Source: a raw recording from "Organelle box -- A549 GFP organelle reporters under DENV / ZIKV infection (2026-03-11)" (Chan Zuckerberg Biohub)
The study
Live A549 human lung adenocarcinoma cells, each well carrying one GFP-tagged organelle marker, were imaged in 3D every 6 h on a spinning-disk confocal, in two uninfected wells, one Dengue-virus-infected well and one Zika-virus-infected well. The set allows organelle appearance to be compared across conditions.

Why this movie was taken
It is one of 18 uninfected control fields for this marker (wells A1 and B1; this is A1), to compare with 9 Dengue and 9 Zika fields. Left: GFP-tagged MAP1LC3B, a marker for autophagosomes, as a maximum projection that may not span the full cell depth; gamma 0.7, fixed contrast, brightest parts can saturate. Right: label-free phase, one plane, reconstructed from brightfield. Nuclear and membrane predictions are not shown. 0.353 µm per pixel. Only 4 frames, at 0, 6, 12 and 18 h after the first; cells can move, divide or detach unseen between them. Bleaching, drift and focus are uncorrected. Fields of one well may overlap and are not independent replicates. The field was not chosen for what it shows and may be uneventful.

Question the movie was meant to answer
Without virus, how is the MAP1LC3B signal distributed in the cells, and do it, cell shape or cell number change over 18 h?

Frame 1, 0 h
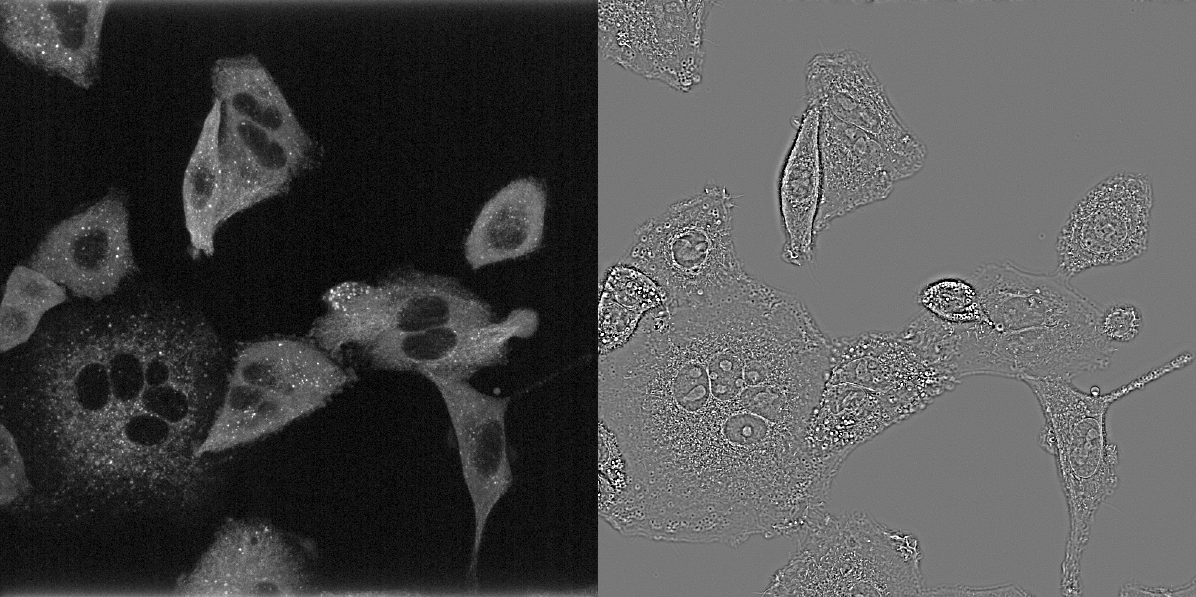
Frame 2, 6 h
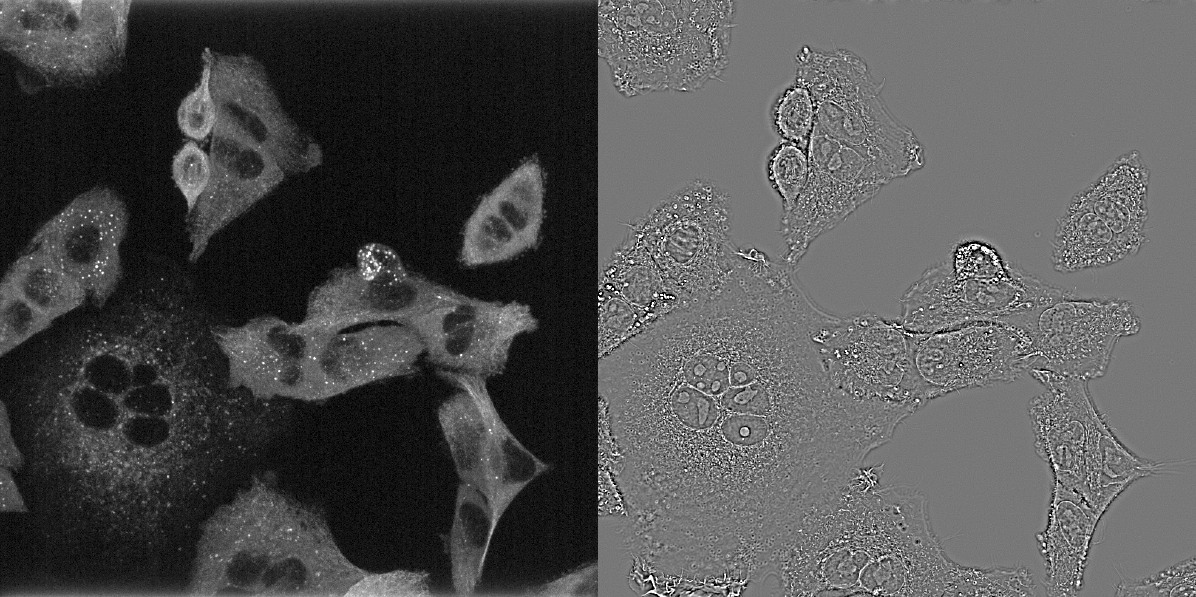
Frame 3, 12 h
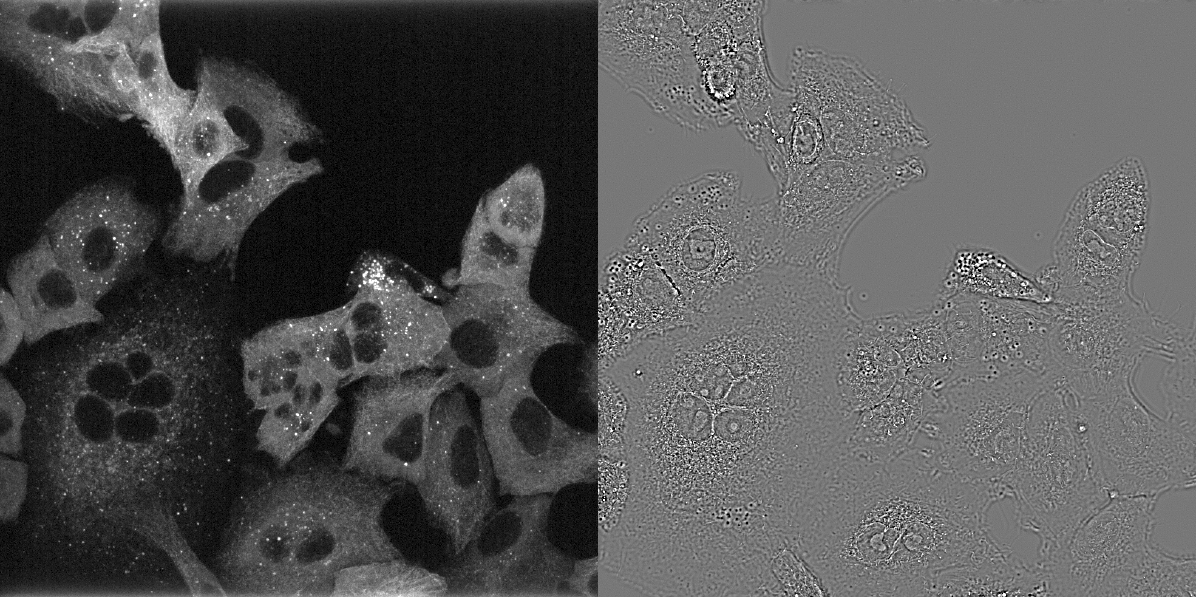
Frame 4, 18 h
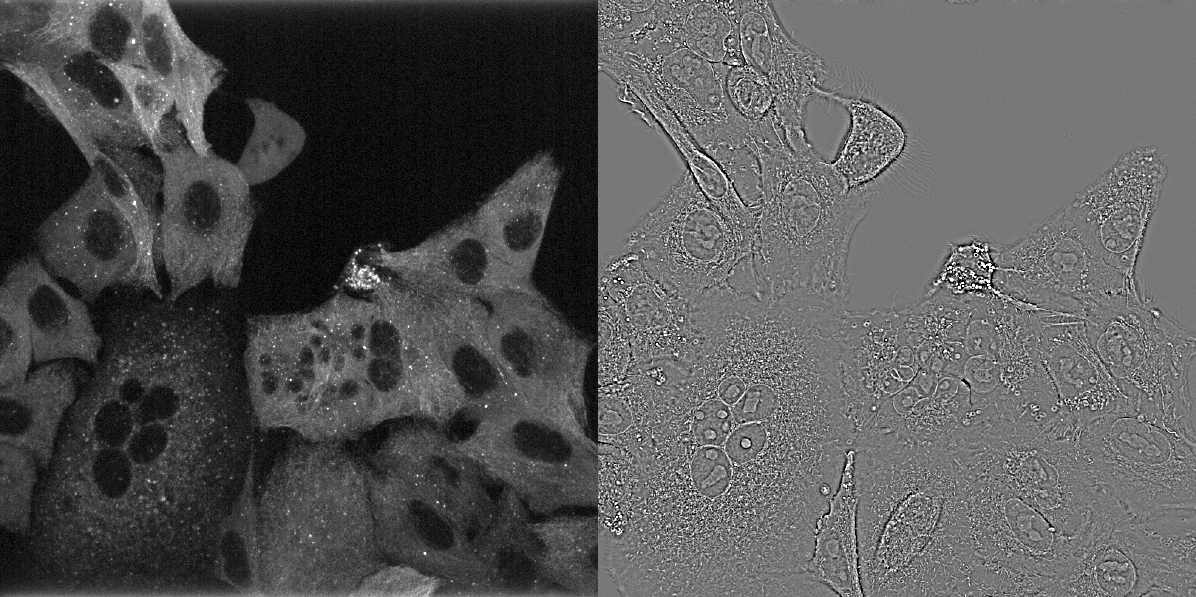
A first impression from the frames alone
Lobed or paired nuclei give way within 6 h to many small marker-poor compartments, which then last at least 6 h in two or more adjoining cells. Seen: at 6 h this site holds lobed or paired nuclei. At 12 h it holds about ten small compartments, with a notch and seam between groups. At 18 h the compartments are at least as numerous by eye, more spread out and sharply rounded, and the cells stay flat and attached. Known: multipolar or failed mitosis can leave daughters with many micronuclei. Inference: an already abnormal cell divided badly in the unseen interval and both daughters inherited scattered chromosomes. A less usual alternative is interphase nuclear fragmentation, favoured if compartment number really rises between 12 and 18 h without another division. The cells show no acute death or collapse of the marker, so severe nuclear disorder seems tolerated for hours without virus.

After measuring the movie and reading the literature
Neighbouring cells with many small nucleus-like compartments
At one spot in one uninfected culture of human lung cancer cells, large lobed nuclei were followed within 6 hours by 12 small nucleus-like compartments, and by 15 six hours later, in two or three neighbouring flat cells; an unseen faulty division is the likeliest cause, but neither the division nor DNA was imaged.

What could not be tested comes first. No channel shows DNA, lamina or membrane, and nothing was filmed inside the six-hour interval. Whether a division happened, how many poles it had, and whether every compartment is a nucleus remain inference. The one independent test available, asking whether phase outlines follow the GFP-poor spots, was negative: ring scores beat the random 95th percentile in 3 of 12 spots at 12 h and 2 of 15 at 18 h. Known intact nuclei also failed, so it has no power either way.

The observation itself stands, for one site in one field. At 6 h there are lobed or large nuclei in two apposed cells. At 12 h there are 12 compartments in two groups and at 18 h 15. All 12 and all 15 are darker than 99% of 400 random points in the same cytoplasm, and many approach intact nuclei. Centres were picked by eye. By eye, several 18 h spots have a phase ring and a nucleolus-like body, and seams suggest about three cells.

The maximum projection affects the count. Cytoplasm above or below a nucleus can hide part of it and split its shadow; at 6 h the GFP lobes sit inside larger phase outlines. It could therefore have produced some of the spots, but is unlikely to have produced all. Frame excerpting hides the transition entirely. Automatic counts swing from 8 to 18 at 18 h, so 12 to 15 is not a demonstrated rise, and an intact nucleus seen next to the group at 12 h is untraced at 18 h.

Two of five other movies contain one similar transition each. In an uninfected B1 field, a rounded cell at 12 h is replaced by neighbours with about three and two small nuclei, their seams meeting at a Y. In a Zika field, one nucleus at 0 h is followed by multinucleate neighbours, without a rounded intermediate seen. Neither has as many nuclei per cell. No rate is claimed.

Abnormal mitosis is my best guess (65%; multipolar 45%). Against it: no mitotic cell here, lobes already present at 0 h, and a cell tally that balances without division. Interphase fragmentation is about 15%, vacuoles about 10%. 

No paper accompanies the data. The nearest opened paper, PMC2851613, already shows in HeLa that multipolar mitoses yield micronuclei and multinucleated progeny, with micronuclei persisting up to a cycle and with raised apoptosis. What remains is one untreated A549 example, useful as a caution when reading control wells.

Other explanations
1. Interphase fragmentation or budding of already lobed nuclei: about 15%. For: lobes at 0 and 6 h; cell tally balances without division. Against: its key prediction, a rise without division, is not established (12 to 15 by hand; automatic counts unstable), and an intact nucleus at x 339, y 350 at 12 h cannot be identified at 18 h, so another cell may have contributed.
2. Vacuoles or other organelle-free spaces: about 10%. For: phase-outline test did not confirm nuclei (2 of 15 at 18 h). Against: that test also missed known nuclei; several rings with nucleolus-like bodies by eye.
3. Unrelated multinucleate cells moving in: about 5%. Against: none seen nearby at 6 h; for: cells move tens of µm per interval.
4. Projection splitting fewer, larger nuclei into several shadows: about 5% as the whole explanation, but likely for some spots; 6 h GFP lobes lie within larger phase outlines.
Within the mitosis explanation, slippage or failed cytokinesis without multipolar cleavage takes about 20 of the 65 points.

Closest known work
Nearest: PMC2851613 (opened): HeLa H2B-GFP time-lapse, mainly with hydroxyurea plus an untreated control; multipolar mitoses frequently give micronuclei and multinucleated or small-nucleus cells, and micronuclei persist up to one cell cycle. Same: proposed route and persistence. Differs: cell line, drug, DNA label. It also reports more apoptosis in micronucleated cells (16 of 53 against 38 of 321), so six hours' survival here says little.
PMC9957731 (opened): nuclear fragmentation and micronuclei in polyploid giant ovarian cancer cells; different cells, continuous imaging.
PMC13325660 (opened): spontaneous tripolar mitosis in MCF10A with viable progeny.
PMC6199859 (opened): polynucleated A549 cells after staurosporine, not in untreated cultures.
PMC2289843 (abstract only): chromosome segregation in multipolar cancer mitoses.
Left as new: only one untreated A549 GFP-MAP1LC3B example with 12-15 compartments over two or three cells.

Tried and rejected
Automatic counts: one script gave no output; the other was threshold-dependent and merged background. Phase ring and contour tests: negative and failed their positive controls (a check stopped with a script error before 18 h, rerun in 39). Total-area conservation: dropped, since the projection hides parts of nuclei. First null at 12 h was contaminated by cell edges and replaced. Lineage 6-12 h: unresolved by eye. Not possible here: z-stacks, nuclear or membrane predictions, shorter intervals.

